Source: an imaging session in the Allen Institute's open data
# Inhibition in the visual cortex of a mouse that is not doing its task

For an hour, a striped pattern flashed in front of a mouse that could earn water by licking whenever the stripes turned. It hardly ever did. It sat, shuffled its feet, and drank when water came for free. Then the flashes stopped, and the inhibitory neurons near the surface of its visual cortex became more active than in any equally long stretch of that hour.

This recording follows 591 such neurons early in training, with almost no running and no sign of task performance. Their shared activity rose and fell with small body movements. Beneath that they kept an accurate account of the screen. They registered the changes that the mouse let pass, and they distinguished patterns that the task treats as identical.

## The circuit and the experiment

Inhibitory interneurons set how strongly, and when, the excitatory cells of the cortex can fire. Other work divides them into a few families. Parvalbumin cells inhibit cell bodies and somatostatin cells inhibit dendrites. VIP cells, concentrated in the upper layers, mainly inhibit other interneurons, and neurogliaform cells supply slow inhibition in and near layer 1. Here all families carried the same calcium indicator, jGCaMP8s, so any family name given to a group of cells below is a guess.

The mouse was a four-month-old male. Eight planes in one column of primary visual cortex, 400 µm wide, were imaged about 11 times a second. "Upper cells" are the 295 at depths of 40–158 µm, in layer 1 and upper layer 2/3. "Deeper cells" are the 296 at 200–312 µm. Activity is given as percent change in fluorescence from each cell's baseline (ΔF/F), and differences in percentage points.

A grating appeared for 0.25 s every 0.75 s, with grey in between, 4,800 times. After about a dozen repeats it turned by 90°. The mouse licked in time for 8 of 304 changes (2.6%), much as it did for sham changes (1 of 45). Yet it licked within a second of 29 of its 30 free drops of water, so it was awake and willing to drink. Its wheel advanced only about five metres in the hour, through brief back-and-forth movements that I call fidgets. These filled about a third of the time. "Still" below means that the wheel was still; the face and pupil were not measured.

## 1. Upper interneurons surge when the flashes stop

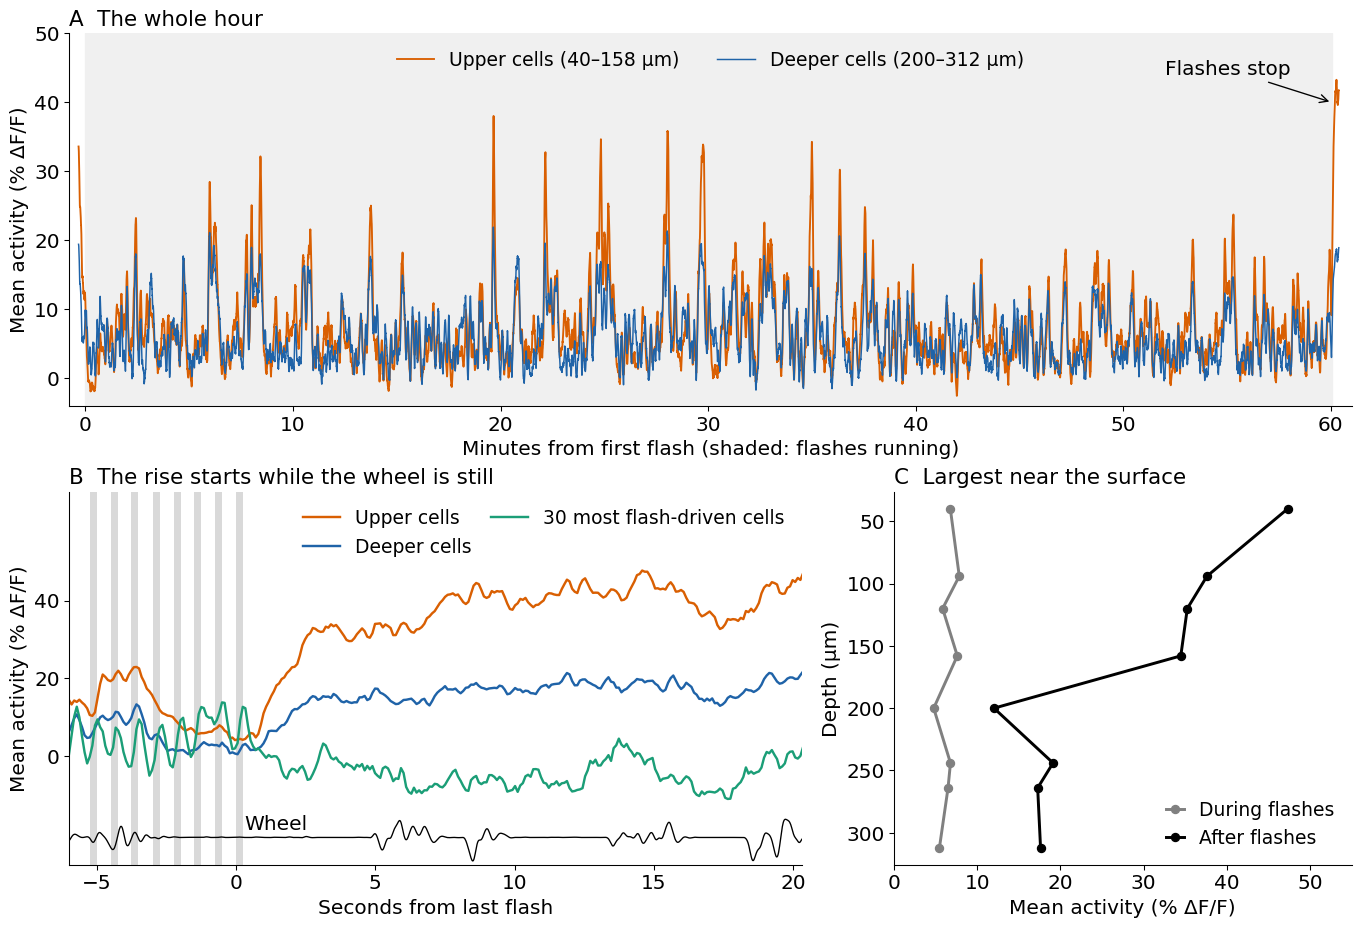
During the flashes, upper cells averaged 7% ΔF/F. From 2 to 20 s after the last one they averaged 38%, against 28% in their most active 18 s of the task. Deeper cells rose from 6% to 17%. The rise was greatest at the shallowest depth, where activity reached 47%. In all, 187 cells (32%) were more active than in any 18 s of the preceding hour. The climb began about 0.9 s after the last flash came on, just after the next was due, and had not subsided when imaging ended.

Fidgeting does not explain it. The wheel stayed still for the first 4.9 s, during which upper cells reached 31%; their highest value in comparable still periods of the task was 18%. Nor did every cell simply brighten. Of the 30 cells most strongly driven by flashes, 26 fell below their task average, while cells that flashes normally suppressed rose from 10% to 46%.

One likely contribution is release from suppression. VIP cells are known to be suppressed by familiar images in this task and to ramp up when one is omitted (Garrett and colleagues, eLife, 2020). That ramp may be recovery from the previous image rather than a response to a broken expectation (Nitzan and Buzsáki, Science Advances, 2025). Here, upper cells were also elevated before the first flash, averaging 19%, and they tended to be the same cells (rank correlation 0.51). They can therefore be highly active without a missed flash. But that episode coincided with the start of imaging, which may have alerted the mouse, and it faded from 35% to 12% before any grating appeared. The absence of flashes alone did not hold the cells high.

Other signs also point beyond release. Upper cells with no reliable flash response rose about as much at the end as suppressed ones (36 against 40 points). Many flash-excited cells set records, and the pattern across cells resembled that of large spontaneous bursts during the task (rank correlation 0.59). The ending may have aroused the mouse without moving its feet. It happened only once, so the two contributions cannot be separated.

## 2. In a still mouse, flashes bring two dips and a rebound

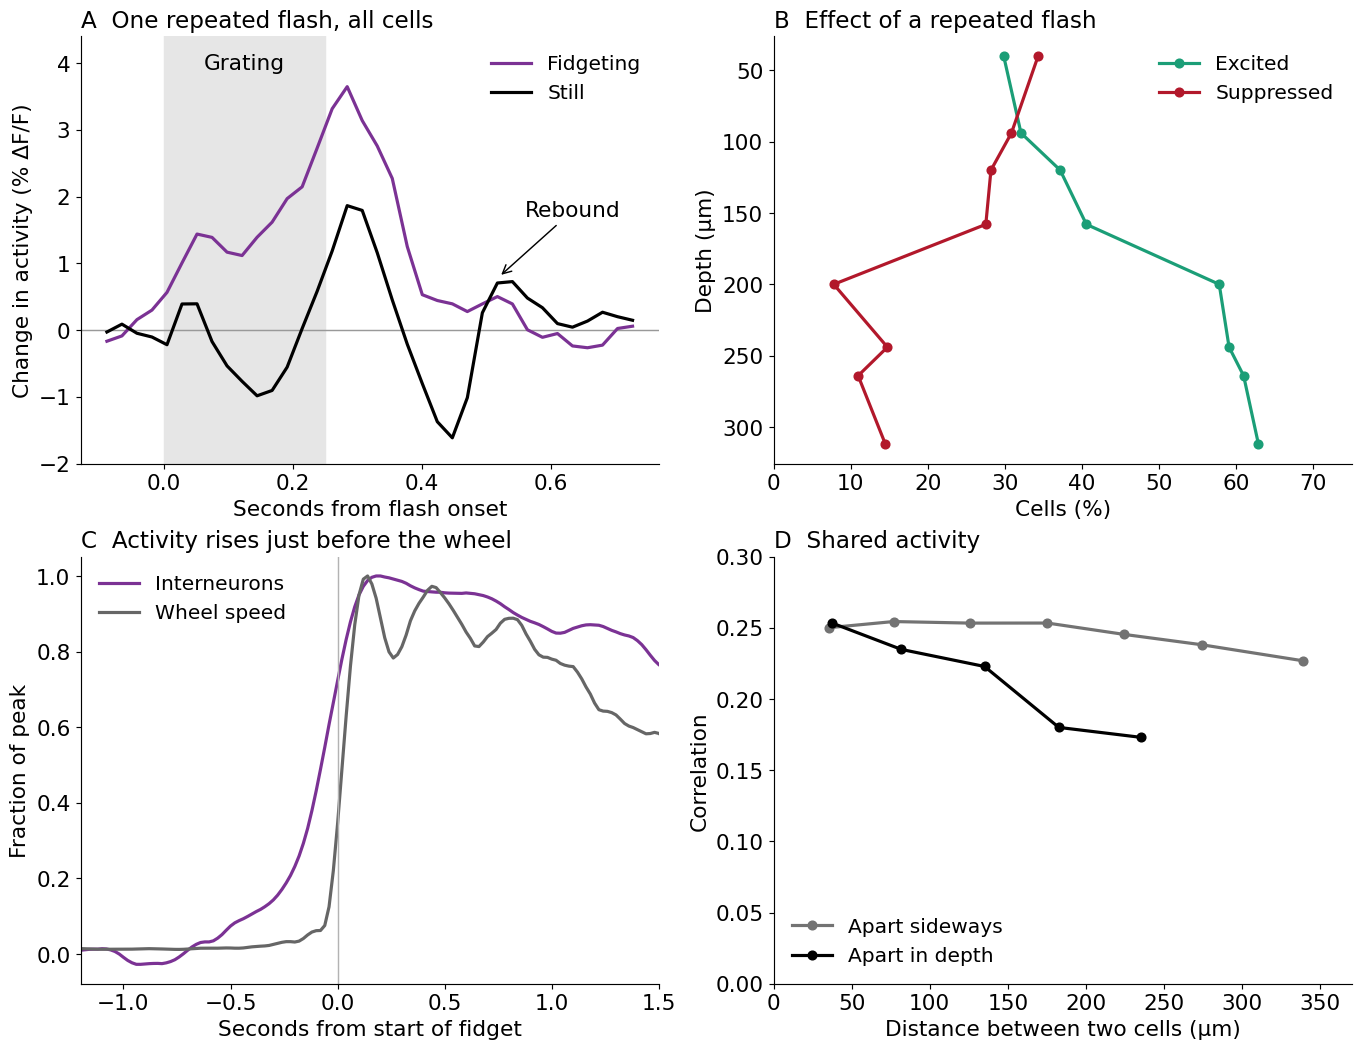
When the mouse was still, a repeated flash produced three peaks of activity (panel A). A small one came about 0.04 s after onset, so soon that all these timings may run a few tens of milliseconds early. The largest came at 0.30 s, just after the grating vanished, and a third followed at 0.52 s. Between them, at 0.15 and 0.45 s, the population dipped below its pre-flash level. For much of the time that the grating was on the screen, the average interneuron was less active than before it appeared.

The peaks are about a quarter of a second apart, a rhythm near 4 Hz. The first two could be responses to the grating's appearance and disappearance, although the second starts to climb while the grating is still on. Nothing happens on the screen to cause the third. This rebound measured 1.7 points from the preceding dip and was reliable in 59% of cells, at all depths.

During fidgets it all but vanished. The rebound shrank to −0.1 points and was detectable in fewer than one cell in ten. The early dip changed sign, from 0.8 points below the pre-flash level to 1.4 above, and the main peak doubled. The contrast held when still and fidgeting periods had similar background activity, so it is not a ceiling effect. The waveform scaled with the brightness of the tissue, as stray light from the screen would not.

Mouse visual cortex is known to oscillate near 5 Hz after familiar stimuli (Gao and colleagues, Journal of Neuroscience, 2021). My guess is that the resting loop between thalamus and cortex answers each volley with a pause and a rebound, and that arousal takes it out of this mode. A 0.25 s flash would suit such a resonance well. However, the population showed no clear rhythm of its own apart from the flashes, so a single pause and recovery after each offset remains a fair alternative.

## 3. Depth matters more than sideways distance

Over the whole hour, repeated flashes excited 60% of deeper cells and suppressed 12%. Among upper cells the two effects were nearly balanced, with 35% excited and 30% suppressed (panel B). That balance mixes two states. In stillness, flashes excited 17% of upper cells and suppressed 40%; during fidgets they excited half and suppressed only 6%. Deeper cells were more often excited than upper cells in both states.

A cell's response was stable, correlating at 0.90 between the two halves of the hour. The contrast between depths remained when every cell that might have appeared in two planes was left out. It also survived full subtraction of the glow from the surrounding tissue, a harsh test that left 44% of deeper and 20% of upper cells excited. The abruptness of the step between 158 and 200 µm is less certain, because the upper and deeper planes were imaged with different beams.

Shared fluctuations were also layered (panel D). Two cells at similar depths had a correlation of 0.25 when nearly side by side, and 0.24 when about 250 µm apart. A similar separation in depth lowered it to 0.17.

Most of the shared activity thus spans the column, while a smaller part is organised in broad horizontal sheets. Known anatomy offers a likely reason. Feedforward visual input is strongest in layer 4 and lower layer 2/3, whereas layer 1 receives wide-ranging feedback and neuromodulation. The mixture of cell families also changes with depth. VIP cells, which high-contrast gratings tend to suppress (Millman and colleagues, eLife, 2020), are good candidates for the suppressed upper group.

## 4. A shuffle of the feet recruits nine cells in ten

The wheel typically moved at only 1–2 cm/s during a fidget. Even so, across 216 fidgets that began from rest, 89% of cells increased their activity and 4% decreased it. The population averaged 2.7% ΔF/F in stillness and 11.4% during fidgeting, a gap several times larger than the response to a flash. Wheel movement predicted 41% of the flash-to-flash variance in the population's mean activity, and 12% in the typical single cell, in stretches of the session held out for testing. Which grating was showing, and how often it had repeated, predicted essentially none of that mean.

The cells reached half their peak 0.05–0.1 s before the wheel did (panel C). That lead is close to the timing uncertainty, and does not show that they precede the body's first movement. A slower rise began a few tenths of a second earlier. That early part halved when fidgets preceded by the faintest wheel tremor were excluded, so some of it probably accompanies postural changes already under way. Forward and backward movements recruited the same cells equally. Two thirds of cells still responded after the surrounding glow was fully subtracted. Both facts, and the near-uniform sign of the effect, argue against movement of the brain under the microscope.

Free water added nothing detectable to the population average. Activity rose by 4.2 points after 25 free drops, and by 4.6 points after unrewarded fidgets of matched size. Individual cells did differ: roughly one in ten responded more to water, and a similar number less. The former were mostly deeper cells sensitive to the grating change that accompanied each drop. VIP cells elsewhere carry a cortex-wide reward signal (Szadai and colleagues, eLife, 2022), but if one exists here, it does not stand out from the response to moving.

The likely source is an arousal or motor signal that arrives as movement starts. Interneuron types are known to differ in how such states affect them (Bugeon and colleagues, Nature, 2022). What is striking here is how little movement it takes, and how few cells go the other way.

## 5. The cells register changes that the mouse ignores

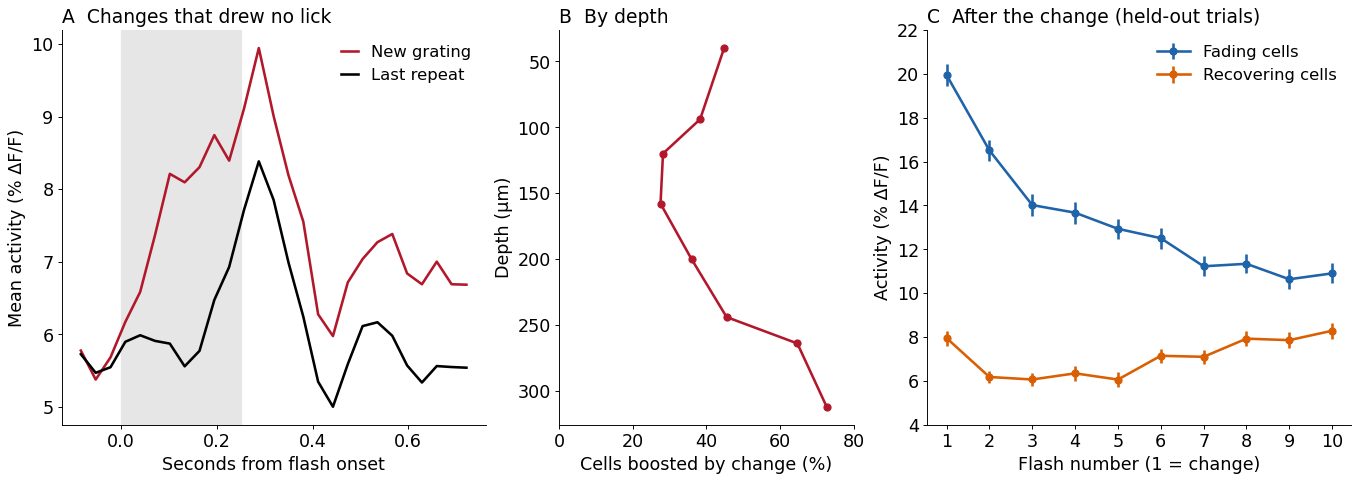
On 284 changes the mouse neither licked nor received water. The interneurons responded regardless. From 0.05 to 0.25 s after onset, the last repeat of the old grating raised activity by 0.5 points, and the new grating raised it by 2.6. The extra activity arrived early, filling the interval in which a repeated flash produces its first dip. Activity was reliably higher for the new grating in 263 cells (45%), and only one cell showed the reverse. After full subtraction of the surrounding glow, 113 cells still showed it.

This was not a by-product of fidgeting. The extra response was nearly as large when the wheel was motionless (1.9 points, against 2.1 overall), and sham changes produced no reliable increase. From a single flash, the population distinguished a change from a repeat with 92% accuracy on held-out trials. Wheel movement did so at the chance level of 50%.

The signal was most widespread at the bottom of the column, in 73% of cells at 312 µm against 28% at 120–158 µm, a gradient carried by the brighter cells. The apparent second maximum at 40 µm (45%) is doubtful. It disappeared when the surrounding glow was fully subtracted, and that plane was imaged together with the deepest one, whose signal can leak into it.

The simplest mechanism is adaptation. Inputs carrying the repeated grating weaken, and the turned grating arrives through rested ones. The deep bias fits a feedforward origin, and no prediction needs to be invoked. Whatever kept this mouse from performing, the information it needed was present in its primary visual cortex. With only eight successes, the session cannot show what is different when the mouse does act on a change.

## 6. After a change, some cells fade while others recover

Two opposite trends unfolded over the next seven seconds. With movement accounted for, 30 cells were less active on the eighth to tenth flashes than on the second and third. About 90 others were more active. Both groups lay mostly in the deeper planes (25 and about 75 cells respectively).

The trends held when cells were chosen on half of the trials and measured on the rest (panel C). Fading cells gave a large response to the change, then declined from 15% to 11%. Recovering cells responded little to the change, dropped to 6% for the next few flashes, and climbed back to 8%. When the flashes ended, most fading cells fell below their task average, while recovering cells rose along with most other interneurons.

The recovery is the weaker result. It was largely a slow shift in level rather than a growing response in each cell, although the population's peak at 0.30 s did grow with repetition. Without the allowance for movement, the counts were 28 fading and about 45 recovering, so the existence of both groups is firmer than their ratio.

Depressing and sensitizing interneurons are known to coexist in visual cortex (Heintz and colleagues, Nature Communications, 2022). One guess is that the fading cells, perhaps somatostatin cells driven by the large grating, inhibit the recovering ones and gradually let go. If so, a change would briefly hand inhibition from one set of cells to another.

## 7. Gratings of the same orientation look different to interneurons

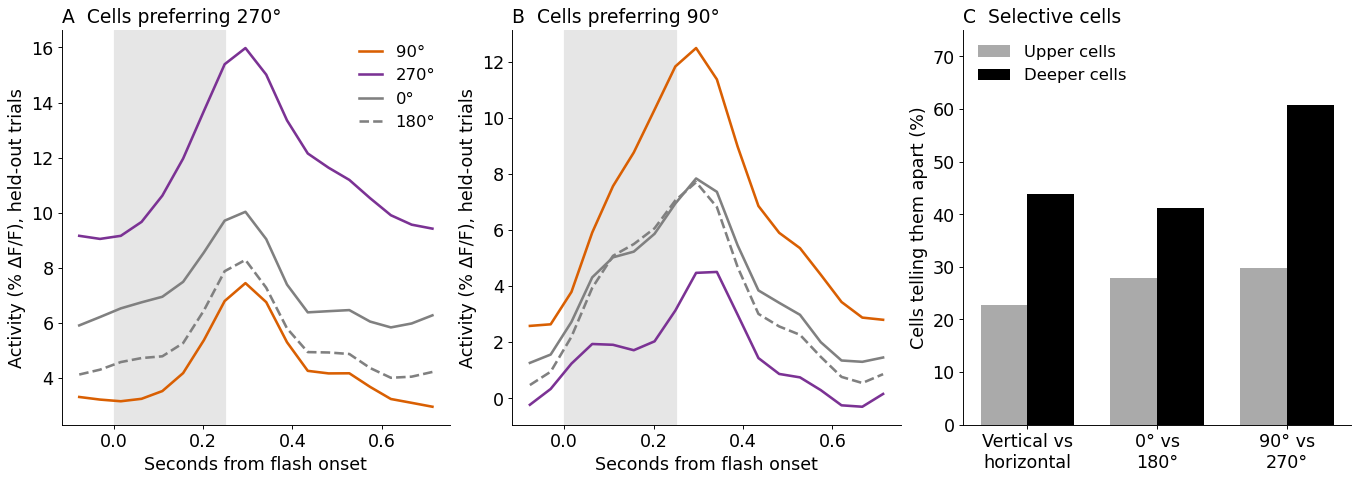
The gratings came at four angles: 0°, 90°, 180° and 270°. A half-turn leaves the orientation of stripes unchanged and can only shift where the light and dark bars fall. The mouse was never asked to tell 90° from 270°, or 0° from 180°.

Its interneurons did so anyway. In all, 268 cells (45%) distinguished 90° from 270°, and 204 (35%) distinguished 0° from 180°. Pairs of perpendicular gratings were distinguished by similar numbers, between 156 and 248 cells. A single flash was enough for the population to tell 90° from 270° with 99% accuracy and 0° from 180° with 93%, compared with 96% for vertical against horizontal. Accuracy remained high when the mouse was still, and fell to chance when the labels were shuffled.

The differences were large. Cells that preferred 270° in the first half of the session averaged 13% for it in the second half, against 5% for 90°. Most of that gap persisted through the grey intervals. Preferences were also lopsided: 217 of the 268 cells favoured 270°, and 161 of the 204 favoured 0°. The population's bias towards 270° was absent on the first flash after a change and built up over the next few. Cells lying nearly above one another had a weak but reliable tendency to share these preferences, whereas their preferences for vertical or horizontal were unrelated.

The probable explanation is that this whole column looks at one small part of the screen. In the published protocol each bar is about 12° wide, so a half-turn could exchange a mostly dark patch for a mostly light one. Interneurons are thought to pool many nearby excitatory cells. Pooling would blur orientation preferences, which are intermingled in the mouse, but would preserve a shared bias for light or dark at one location. This is an inference, since neither the displayed images nor the receptive fields were available.

## What this adds up to

In this one mouse, interneuron activity had a common component and a layered one. Nearly all interneurons followed small movements, and during those movements a flash passed through the circuit differently, with sustained excitation in place of dips and rebounds. Deeper cells carried more of the detail about what was on the screen and whether it had changed. Upper cells were more often suppressed by the flashes and were most active once they ended.

None of this required the mouse to perform the task, though the session cannot say whether it had yet to learn the rule or was simply disengaged. That makes it a useful point of comparison: change signals and slow trends between changes, when seen in an expert animal, need not depend on its acting on what it sees.

